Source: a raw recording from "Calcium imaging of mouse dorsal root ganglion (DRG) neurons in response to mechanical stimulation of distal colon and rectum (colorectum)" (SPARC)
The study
The authors harvest mouse colorectum, spinal nerves and attached T12 to S1 ganglia, keep them in warm Krebs solution, and record ganglion neurons while the colorectum is stimulated mechanically, then chemically, to map which neurons respond and in which ganglia.

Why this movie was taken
It is one of many recordings made to survey colorectal neurons ganglion by ganglion; nobody chose it for what it shows. It is the T13 ganglion of a male, 18.7 weeks, zymosan group (treatment not described). VGLUT2 sensory neurons express GCaMP6f, brighter when calcium rises. Widefield. The stimulus, read from the file name, is probably graded distension (15 to 60 mmHg); onset times are not recorded. Top: fluorescence, reduced in size. Bottom: the same field aligned, each spot's rise over baseline relative to its surroundings (black none, white 4%), lightly smoothed; it hides field-wide changes, and movement, focus shifts or debris can light it up. One frame in 12 of 2100 is kept (175), so brief events can be missed. No time stamps; complete recordings in the series last about 30 to 35 s. Scale unknown.

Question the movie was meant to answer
Do any neurons in this ganglion change their calcium signal during colorectal stimulation, and if so which and when?

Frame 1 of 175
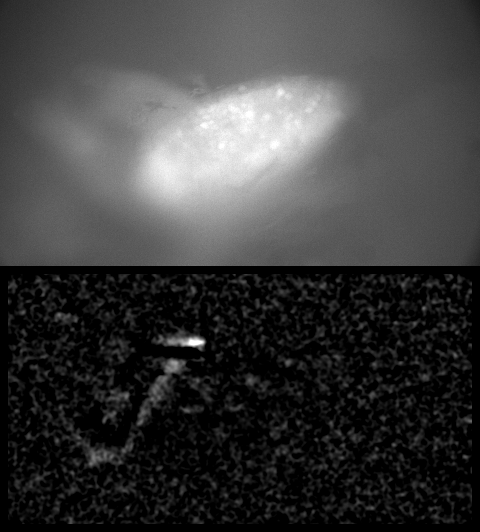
The T13 ganglion is a capsule of sensory cell bodies in line with its nerve, here an elongated body with two dimmer, out-of-focus limbs at one end, probably its root and nerve trunk. Each neuron sends one axon branch to the periphery and one toward the spinal cord, and its glutamate-releasing (VGLUT2) population carries GCaMP6f. When colorectal stretch opens mechanically gated channels in an ending, spikes travel to the ganglion and can invade the soma, where voltage-gated calcium channels admit calcium and the reporter brightens. Thoracolumbar ganglia serve the colon through the splanchnic nerves, but in other tracing work colonic afferents are a small minority of the neurons, so few responders would be expected here. Distension will probably test which of them fire, and zymosan, often used to inflame the colon, might have sensitised them.

No neuron is convincingly active yet. Several dozen somata stand out against a diffuse glow from deeper cells and axons, but standing brightness reflects reporter amount and focal depth as well as resting calcium. The strongest change is a streak with a dark partner at the cleft between ganglion and nerve, continuing along the ganglion's edge: this is tissue displacement, not calcium entry, because it follows borders rather than round cell bodies.

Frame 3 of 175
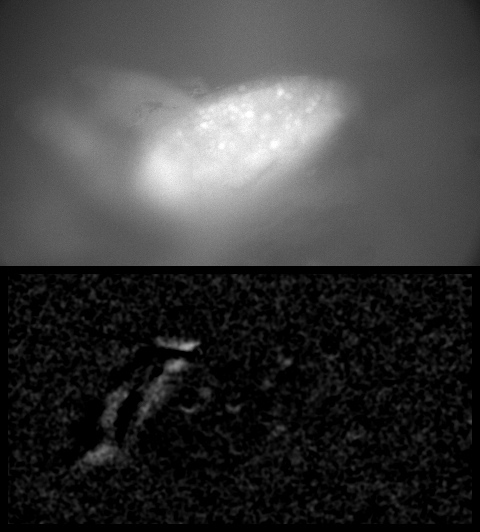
The ganglion and its nerve are still shifting mechanically, and no neuron shows a convincing calcium response. The streak at the cleft weakens while paired bright and dark bands strengthen along the nerve-side end of the ganglion, so the displacement is being redistributed along the tissue border. The preparation is probably settling or being tugged through its nerve. Colorectal distension could pull on it this way, but so could bath flow, and with no onset time these cannot be separated.

Thin crescents inside the ganglion are probably dust on the optics, lit as the tissue shifts beneath it, because calcium entering a soma should brighten most of its profile. Two faint, compact spots, one among the somata near the nerve-side end and one near the far end, persist but hardly strengthen. They could be weakly active cells, but the movement around them makes displacement just as likely. If the usual recording length applies, this interval lasts about 0.4 s, so a slow GCaMP6f rise could still be developing.

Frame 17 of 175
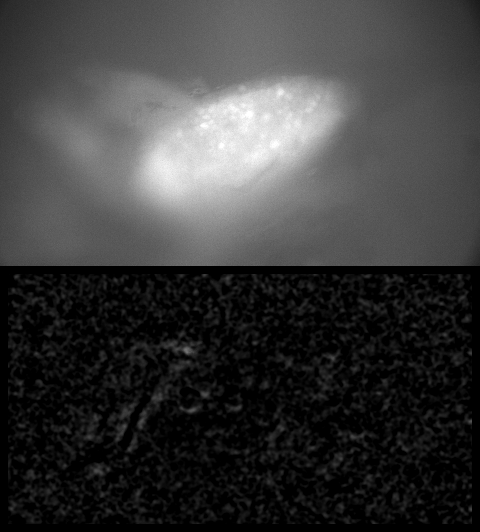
The ganglion and its nerve are settling toward the position they hold in the baseline, and still no neuron shows a convincing calcium response. The paired bands at the nerve-side end narrow and fade progressively, and the cleft streak weakens last. This steady relaxation, without jerks or a new pull, suggests slack easing out of the nerve or tissue coming to rest in the bath. A fresh distension tugging on the nerve would more likely have strengthened the bands.

If the usual recording length applies, this interval spans about 2.5 s, ample for GCaMP6f to report a burst of spikes, so the slow rise I allowed for earlier has not appeared. The faint spot toward the far end has sunk into the flicker. The one near the nerve-side end remains, but beside a dark disc with a persistent crescent. Two crescents brighten on the same side, fitting a small residual shift or a fixed optical mark better than calcium entry. Any colonic afferents in view are probably unstimulated, or firing too little to register in their somata.

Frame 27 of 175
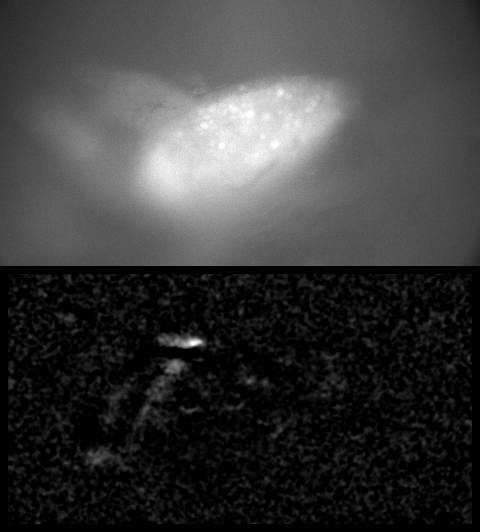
The ganglion and its nerve are moving again, and no neuron has yet given a convincing calcium response. The cleft streak returns unevenly, flaring, easing, then strengthening sharply over the last few frames with a dark band beside it, while dark flecks over the adjoining nerve shift and sharpen. My earlier reading of steady settling therefore described only a lull. A second distension recording of this ganglion starts to shift within a few frames of the same moment, which its two shear recordings do not, so the first pressure step probably begins here and pulls the ganglion through its nerve. Onset was not logged, so this remains an inference.

One candidate deserves following: a faint pair of spots appears at the latest moment among the bright mid-ganglion somata. Calcium entering after a first few spikes could look like this, but a bright soma nudged by the same movement would too. A GCaMP6f response should outlast the displacement and fill the cell body. The two crescents hold their place and strength, as expected of a fixed mark rather than active neurons.

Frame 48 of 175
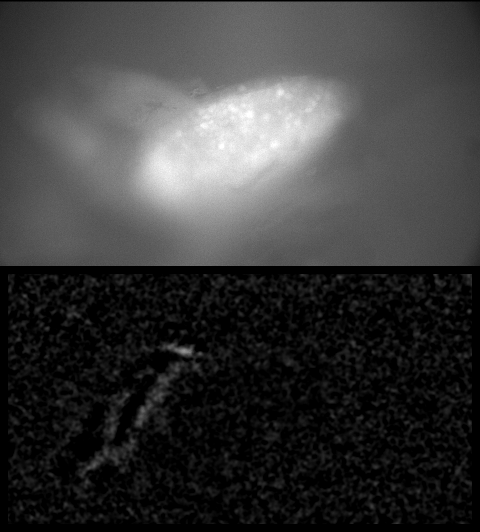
The whole ganglion is pulled aside and held there, probably by the first distension step, while one small region shows a brief, weak signal rise. The displacement develops from about frame 28 and is kept to the end of the interval, at roughly 0.6% of the ganglion's length. The cleft streak and border bands strengthen and weaken on top of it, so the nerve-side end also flexes during the hold. A second distension recording of this ganglion moves at the same time, so the pressure protocol explains this better than bath flow.

Between mid-ganglion and the far end, a soft patch brightens within about three frames, peaks near frame 40 and fades over the next eight, about 1.5 s. In other work GCaMP6f in these somata recovers from a spike in 1 to 2 s (PMC6513768), so a few spikes in a blurred, deeper neuron would fit. The patch is faint, and it begins well after the pull.

The mid-ganglion pair of spots fails the test I set: it fades while the displacement continues and never fills a soma. The crescents fade as the ganglion moves, as dust on the optics would once the tissue shifts beneath it.

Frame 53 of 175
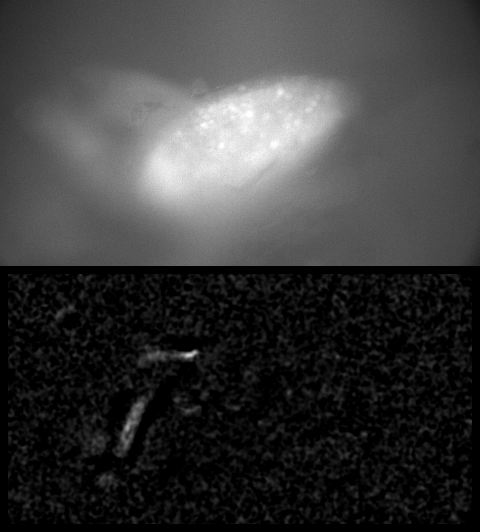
The ganglion springs back to its resting position, probably because the first distension step is released, and still no neuron shows a convincing calcium response. The whole body returns at about frame 53, having been held aside for roughly 25 frames. In other work by this method each pressure step lasted 5 s (PMC6513768); that would make a frame about 0.2 s and the recording about 35 s, matching the usual length.

The nerve-side end moves differently from the rest. The paired bands fade progressively and nearly vanish, then return abruptly with bright and dark sides exchanged along the ganglion's end, and the cleft streak's dark side changes too. Calcium entry would not swap sides across a tissue border. The dark flecks on the nerve also shift, so the nerve is probably bending or sliding as the tension is let go. Slow easing followed by a quick jerk fits the end of a held pull better than regular bath pulsing.

A small crescent returns near the nerve-side end exactly with the jerk, as expected of dust on the optics when the tissue moves beneath it, rather than colonic afferents firing.

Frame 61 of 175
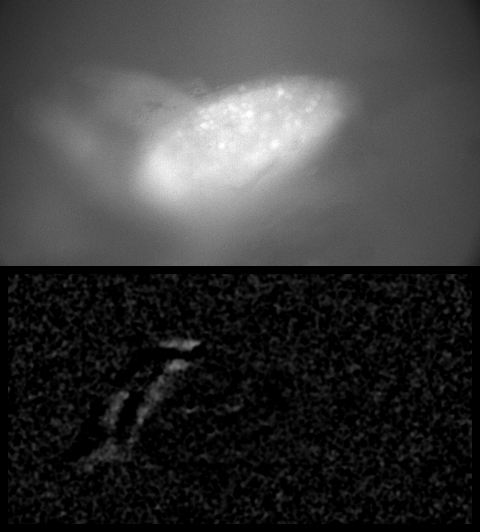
The ganglion rests between pulls and is then drawn aside again, probably by the second distension step, and still no neuron shows a convincing calcium response. The paired bands collapse quickly after the rebound, the cleft streak flares once more, then bright and dark exchange sides at the cleft and along the ganglion's end at about frame 61. If each step lasts 5 s, the rest took about 1.5 to 2 s. The dark flecks on the nerve shift and sharpen at the last moment, so it is probably also tilting or changing depth.

A second distension recording of this ganglion is pulled again within two or three frames of the same moment, so this movement probably follows the pressure protocol rather than irregular sway.

The soft patch between mid-ganglion and the far end brightens faintly again at about 56 to 60. That would fit renewed sparse firing in the same deeper neuron, but it is barely above flicker. The crescent near the nerve-side end persists even when displacement almost vanishes, stays thin and never fills a cell body, as expected of a fixed optical mark.

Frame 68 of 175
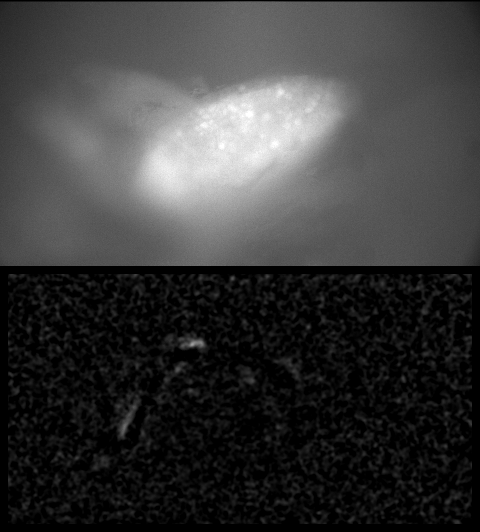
The ganglion is being drawn aside for the second time, probably by a higher distension step, and still no neuron shows a convincing calcium response. The displacement grows through the interval. The paired bands at the border peak early, then thin and fade over about a second, and at the end the cleft streak and a short band on the ganglion's end sharpen again, so the nerve-side end is still adjusting under the pull.

The crescents near the nerve-side end become faint as the tissue moves, in keeping with a fixed mark on the optics.

In the last two frames faint patches emerge, one among the mid-ganglion somata and one between there and the far end. The second lies where a soft, brief rise appeared near frame 40, so it may be the same deeper neuron firing a few spikes again; the first is less certain, because the border is moving and the flecks on the nerve blur. Near the upper rim at the far end a very weak brightening comes and goes from about frame 63, too close to flicker to call. Real GCaMP6f responses should strengthen within individual somata.

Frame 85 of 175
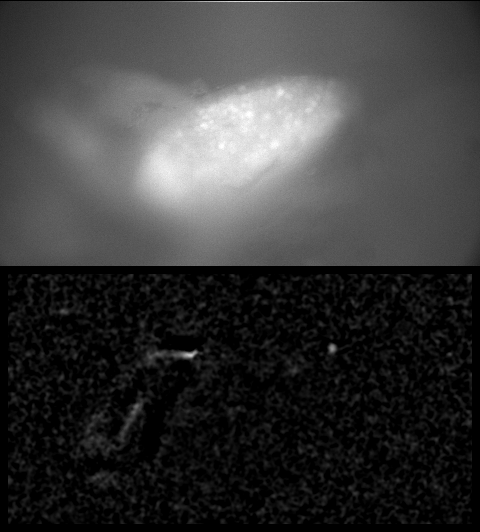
One neuron at the far end of the ganglion is probably taking up calcium, the first good candidate in this recording. A compact, round spot near the ganglion's upper rim emerges at about frame 75, is clear by 76, then strengthens in the same place through to the latest frame. It has no dark partner and is about the size of a soma. If each distension step lasts 5 s, the rise so far takes about 2 s, as expected if repeated spikes load the soma faster than calcium is cleared.

It begins while the ganglion is held aside by what is probably the second pressure step, but about 2.5 s after that pull started. A colonic afferent with a delayed response to distension would fit, but spontaneous firing, or a cell coming into focus, remains possible. The candidate keeps rising while the nerve-side border flexes and the cleft streak exchanges its dark side, so movement explains it poorly.

The soft patch between mid-ganglion and the far end brightens twice more, near frames 73 and 83, each time for about a second or less. Brief, repeated rises in one place would suit a deeper neuron firing a few spikes at a time, though they remain faint.

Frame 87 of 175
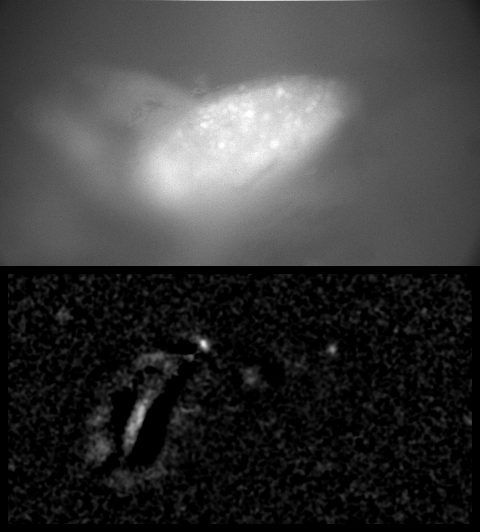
The ganglion snaps back to its resting position, probably because the second distension step has just been released, while the far-end neuron keeps its raised calcium signal. Within about 0.4 s the nerve-side border gains a broad bright band flanked by dark ones as its rounded margin softens and the flecks on the nerve sharpen. A simple sideways shift would give one bright and dark pair, so the nerve-side end is probably also changing depth. A second distension recording of this ganglion returns to rest at the same moment.

The far-end spot holds its place and soma size through this recoil but stops rising, and looks slightly dimmer at the latest moment. A neuron whose firing has slowed would do this as calcium is cleared, but so would slight defocus, and the dip is barely above flicker. It has outlasted the pull, so the signal is not simply a by-product of the held displacement.

Two new signals are weaker candidates. The intense spot at the tip of the cleft grows where loose tissue is shifting on the ganglion's edge. The mid-ganglion patch is diffuse with a dark neighbour, suggesting tilted somata rather than a colonic afferent firing.

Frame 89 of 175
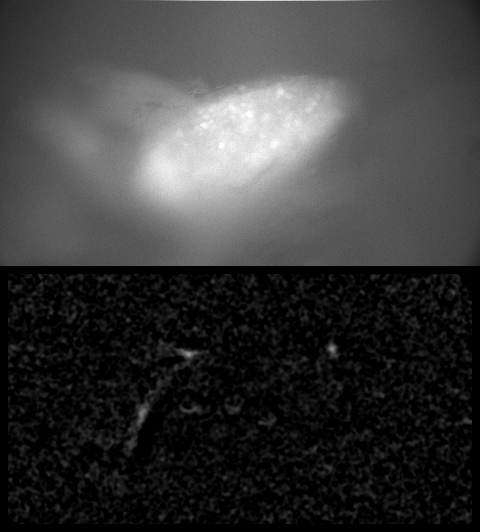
The far-end neuron keeps its raised calcium signal after the ganglion has returned to rest, which strengthens it as the best candidate. Its spot stays the same size and in the same place through the recoil and is essentially unchanged at frames 88 and 89, so the dip I noted was probably flicker rather than slowing activity. Calcium still entering with continued spikes, or being cleared slowly from the soma, could sustain it. The release of the probable pressure step did not end it, so it does not behave like firing that simply follows stretch. A local focus change is not excluded.

The broad bands at the nerve-side border persist for one frame, then collapse to a thin pair within about 0.2 s, as expected of tissue returning to its earlier depth. The cleft-tip spot and the mid-ganglion patch vanish with them, so both were movement, not firing. Crescents lie on the lower side of several round outlines, as they did early in the recording when the ganglion was also at rest. They are probably fixed marks on the optics.

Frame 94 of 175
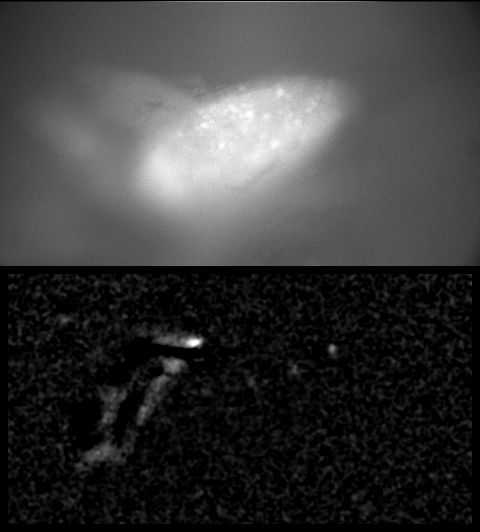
The far-end neuron reaches its highest calcium signal at about frame 92 and then begins to dim as the ganglion is pulled aside for the third time. The rise has lasted about 3.5 s since frame 75 and peaked while the tissue lay at rest, so displacement cannot have produced it. In the raw fluorescence it is about 2% over its surroundings, probably diluted by glow from other depths. Pumps and mitochondria clearing calcium as firing slows could start the decline, but it coincides with the new pull, so slight defocus may contribute.

The pull begins at about 93, probably as the third distension step, and takes about 0.2 s: the cleft flares with a broad dark band beneath it, and several bands spread over the nerve, probably bending or changing depth.

A much fainter patch brightens at about frame 92 between mid-ganglion and the far end, where similar brief rises appeared before. It could be another, deeper neuron firing a few more spikes. The crescents fade away as the ganglion moves, as fixed optical marks would when the alignment changes.

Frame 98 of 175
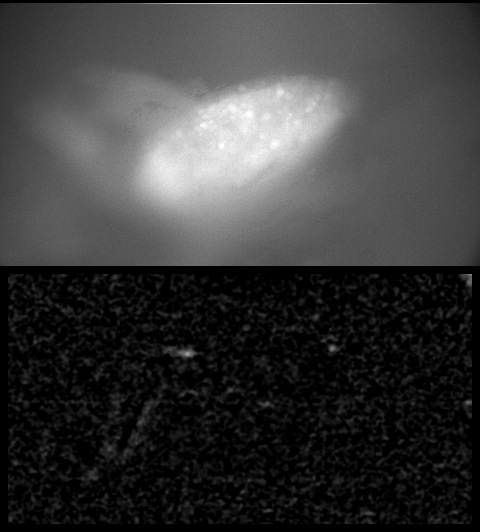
The far-end neuron's calcium signal is falling while the ganglion is drawn further aside and then held. Its spot keeps its place but ends small and modest at frame 98, about a third below its peak. Slow calcium clearance as firing eases would fit. The continuing displacement could also take the cell slightly out of focus, so clearance is not the only reading.

The bands over the nerve thin and nearly vanish within about 0.7 s, but this is not a return to rest: the whole ganglion has moved farther than at either earlier pull, and the border now travels with it. That is expected if the third step of a graded distension pulls harder. The border does not settle evenly: the cleft streak weakens first, while the nerve bands persist until frame 97 and then collapse, so the nerve probably slips into line after the ganglion.

The faint patch between mid-ganglion and the far end has sunk back within about a second. That is too brief for sustained firing, but it would fit a few spikes in a deeper neuron. Faint arcs appear beside round outlines near the nerve-side and middle somata in the last frames, and look like fixed optical marks uncovered by the shift.

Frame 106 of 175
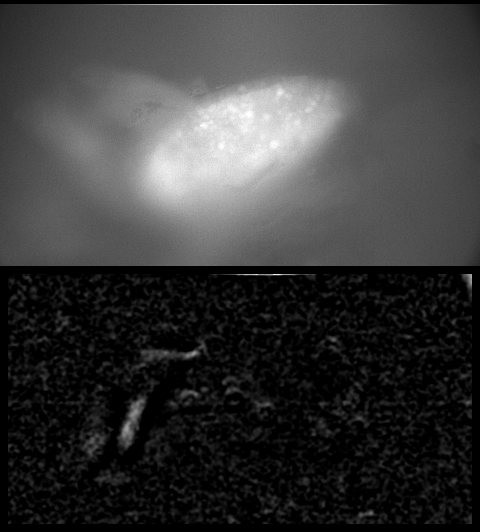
The far-end neuron loses most of its raised calcium signal while the probable third distension step is still held. Its spot dims from frame 99, is small and faint by 103, and is almost gone by 106, about 6 s after it first appeared. If the neuron has stopped firing, pumps and mitochondria clearing calcium would produce this decline. A neuron that encodes stretch should keep firing or fire harder under a stronger pull, so this fall fits ongoing or delayed activity better than a simple response to distension. Slight defocus from the displacement could speed the fade.

The thin arcs left near its place, like the crescents strengthening along the upper edge of several round outlines, are probably fixed marks on the optics. They strengthen together as the ganglion is carried farther beneath them, and similar arcs sit at the same places in other recordings of this ganglion. At the nerve-side border, bright and dark bands rearrange slowly, then broaden quickly over the last two frames, so the nerve-side end is still creeping under the pull. No other neuron shows a convincing sustained response.

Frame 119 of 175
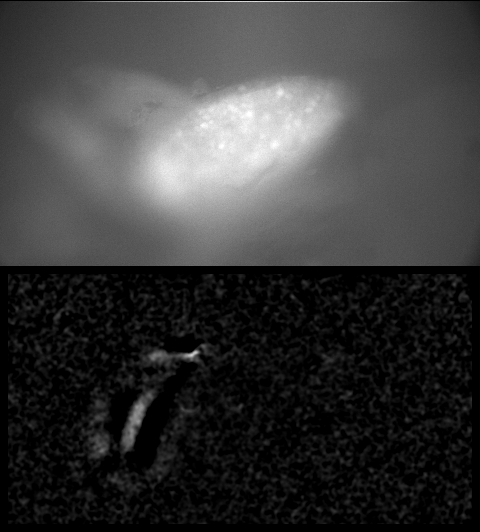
The far-end neuron stays quiet while the ganglion is held aside and then let go: its compact spot does not return, and no other neuron shows a convincing calcium rise over about 2.5 s. Thin arcs linger near its place until about 116, but they accompany the crescents elsewhere and never fill a soma. Calcium has probably been cleared and repeated firing has not resumed.

The crescents at the nerve-side and middle somata keep their shape until frame 115, then fade together and are almost gone by 119. Neurons firing independently would be unlikely to decline in unison without their cell bodies ever filling. Fixed marks on the optics would do so as the ganglion returns to rest.

The whole ganglion is released between about 117 and 119, some 25 frames after this pull began, as expected of a third step equal in length to the first two. The nerve-side border eases under the hold and then swings out strongly with the release, so the nerve and that end lag behind or bend as the rest of the ganglion springs back. Tissue at the cleft alternates between two positions, probably loose connective tissue dragged by the same movement.

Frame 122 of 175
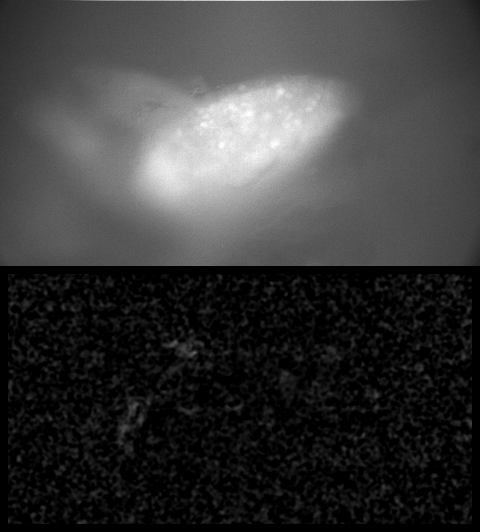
The ganglion is back at rest and its nerve-side end settles into place, while the far-end neuron may be starting to brighten again. The bands at the border and cleft hold for one frame, weaken together, and almost vanish by 122, all within about 0.6 s. This is the tail of the recoil from the third pull: the nerve and that end come to rest slightly later than the ganglion itself.

With displacement so small, a sustained response in a soma should stand out. A weak haze grows at the far-end neuron's place from 120 to 122, not yet a compact spot. A soft patch between mid-ganglion and the far end is faintly visible from 120 and could be a neuron beginning to take up calcium, but flecks just outside the ganglion are about as strong. It lies slightly nearer mid-ganglion than the briefly flickering patch seen earlier. A thin arc near the nerve-side end never fills a soma and is probably a fixed mark on the optics.

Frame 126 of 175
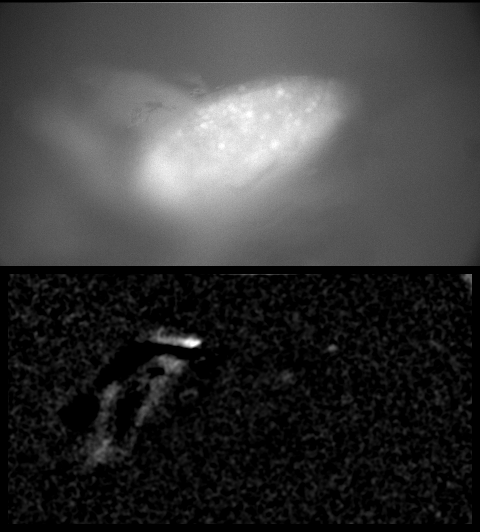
The far-end neuron is probably taking up calcium again. A compact spot emerges from the haze near the upper rim at frame 123, where the earlier response was, and holds through 126 at rather more than half its former strength. It appears while the ganglion lies at rest and stays put when the next pull begins, so neither displacement nor marks on the optics created it. Renewed spikes reloading the soma would fit. It starts just after one probable distension step ends and before the next begins, so it is not an immediate response to stretch; spontaneous firing or a delayed discharge is likelier. A cell returning to focus as the pull is released is not excluded.

The soft patch between mid-ganglion and the far end also persists, faintly and without clear strengthening, so it remains a weak candidate for a second neuron.

From 125 the ganglion is pulled aside once more, within about 0.4 s, probably by the fourth distension step. Several bands and a dark disc over the lower limb suggest that the nerve bends or changes depth as well as sliding. The arc near the nerve-side end sharpens with this movement, as a fixed mark would.

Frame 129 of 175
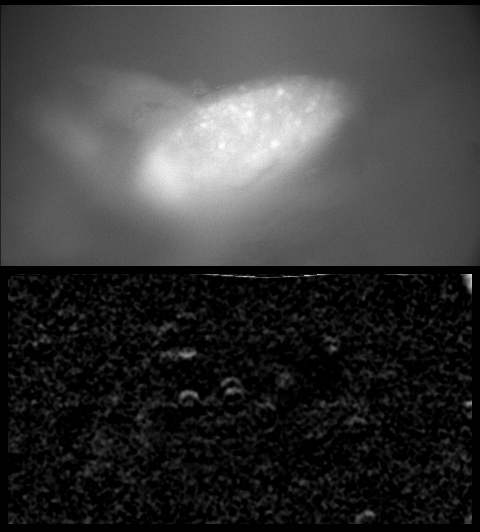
The ganglion is drawn farther aside and held, probably by the fourth and strongest distension step, while the far-end neuron's second calcium rise starts to weaken. The border bands hold through 127, weaken at 128 and nearly vanish by 129, within about 0.6 s. This is not a recoil: the displacement is already the largest of the recording, and the bands fade because the nerve-side end has caught up with the rest. A sustained pull from held distension fits this well.

The far-end spot stays in place but breaks into two small flecks by 129, much as it thinned to arcs around 106. Both times crescents sharpened on other round outlines, and the flecks include a fixed mark that lies close to the cell. The calcium signal underneath is probably falling, but its shape can no longer be trusted. The soft patch nearby persists without strengthening.

Crescents near the nerve-side and middle somata sharpen along the same upper edge as the ganglion moves. They follow its displacement rather than any one cell, so they are dust on the optics, not neurons firing.

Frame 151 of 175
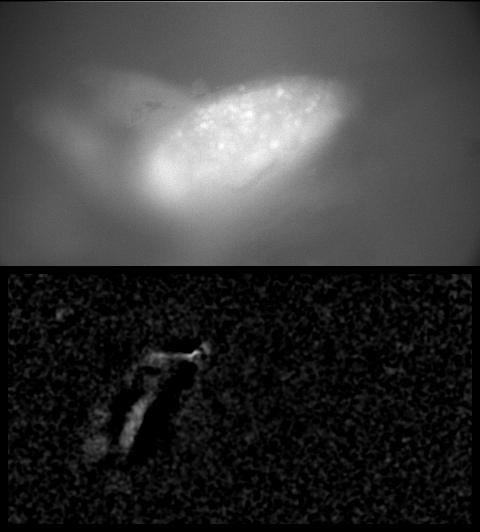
The ganglion stays pulled aside through what is probably the fourth distension step, and no neuron answers it with a convincing calcium rise over about 4 s. The far-end neuron's second signal fades instead: its flecks weaken from 130 and only thin arcs remain by about 140. Calcium clearance after a short bout of firing would fit, so the second, weaker rise may be real, although fixed marks distort its end. A neuron driven by stretch should have brightened most under this, the largest pull.

The soft patch nearby weakens after about 138 but lingers at a low level, too slow and faint to call a response. The briefly flickering patch beside it rises once more near 136, again for about a second. The crescents, including similar arcs outside the ganglion, disappear together at 150 to 151, as fixed optical marks would when the tissue returns.

The displacement grows slightly during the hold, to about 2.5% of the ganglion's length, then collapses at 150 to 151, about 25 frames after it began. The nerve-side border sways modestly during the hold and swings out hard with the release, so the nerve probably bends as the ganglion springs back.

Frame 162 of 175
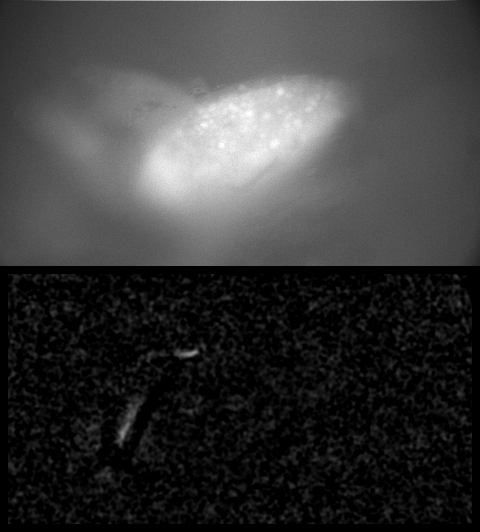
The ganglion relaxes over its last stretch to rest after the fourth pull, and no neuron shows a convincing calcium rise over about 2 s, although the somata stay well enough in register for a sustained response to stand out. The far-end neuron remains quiet, so neither an after-discharge nor renewed spontaneous firing is loading its soma detectably. Brief or weak firing could still be missed. The soft patch between mid-ganglion and the far end is only a trace, and a faint patch in the nerve-side half stays close to flicker.

Most of the return happened in the first moments, but a small displacement remains until about 158 and is gone by 159, as expected of tissue that creeps back after being stretched. The nerve-side border holds its bands through 153, recoils sharply by 155, then swings out part-way at 157 and eases again by 162, with bright and dark sides in the same order. A second distension recording of this ganglion shows a similar slow tail, so recovery from the pressure step explains it better than bath flow. The crescents stay almost absent now that the ganglion lies near its resting position.

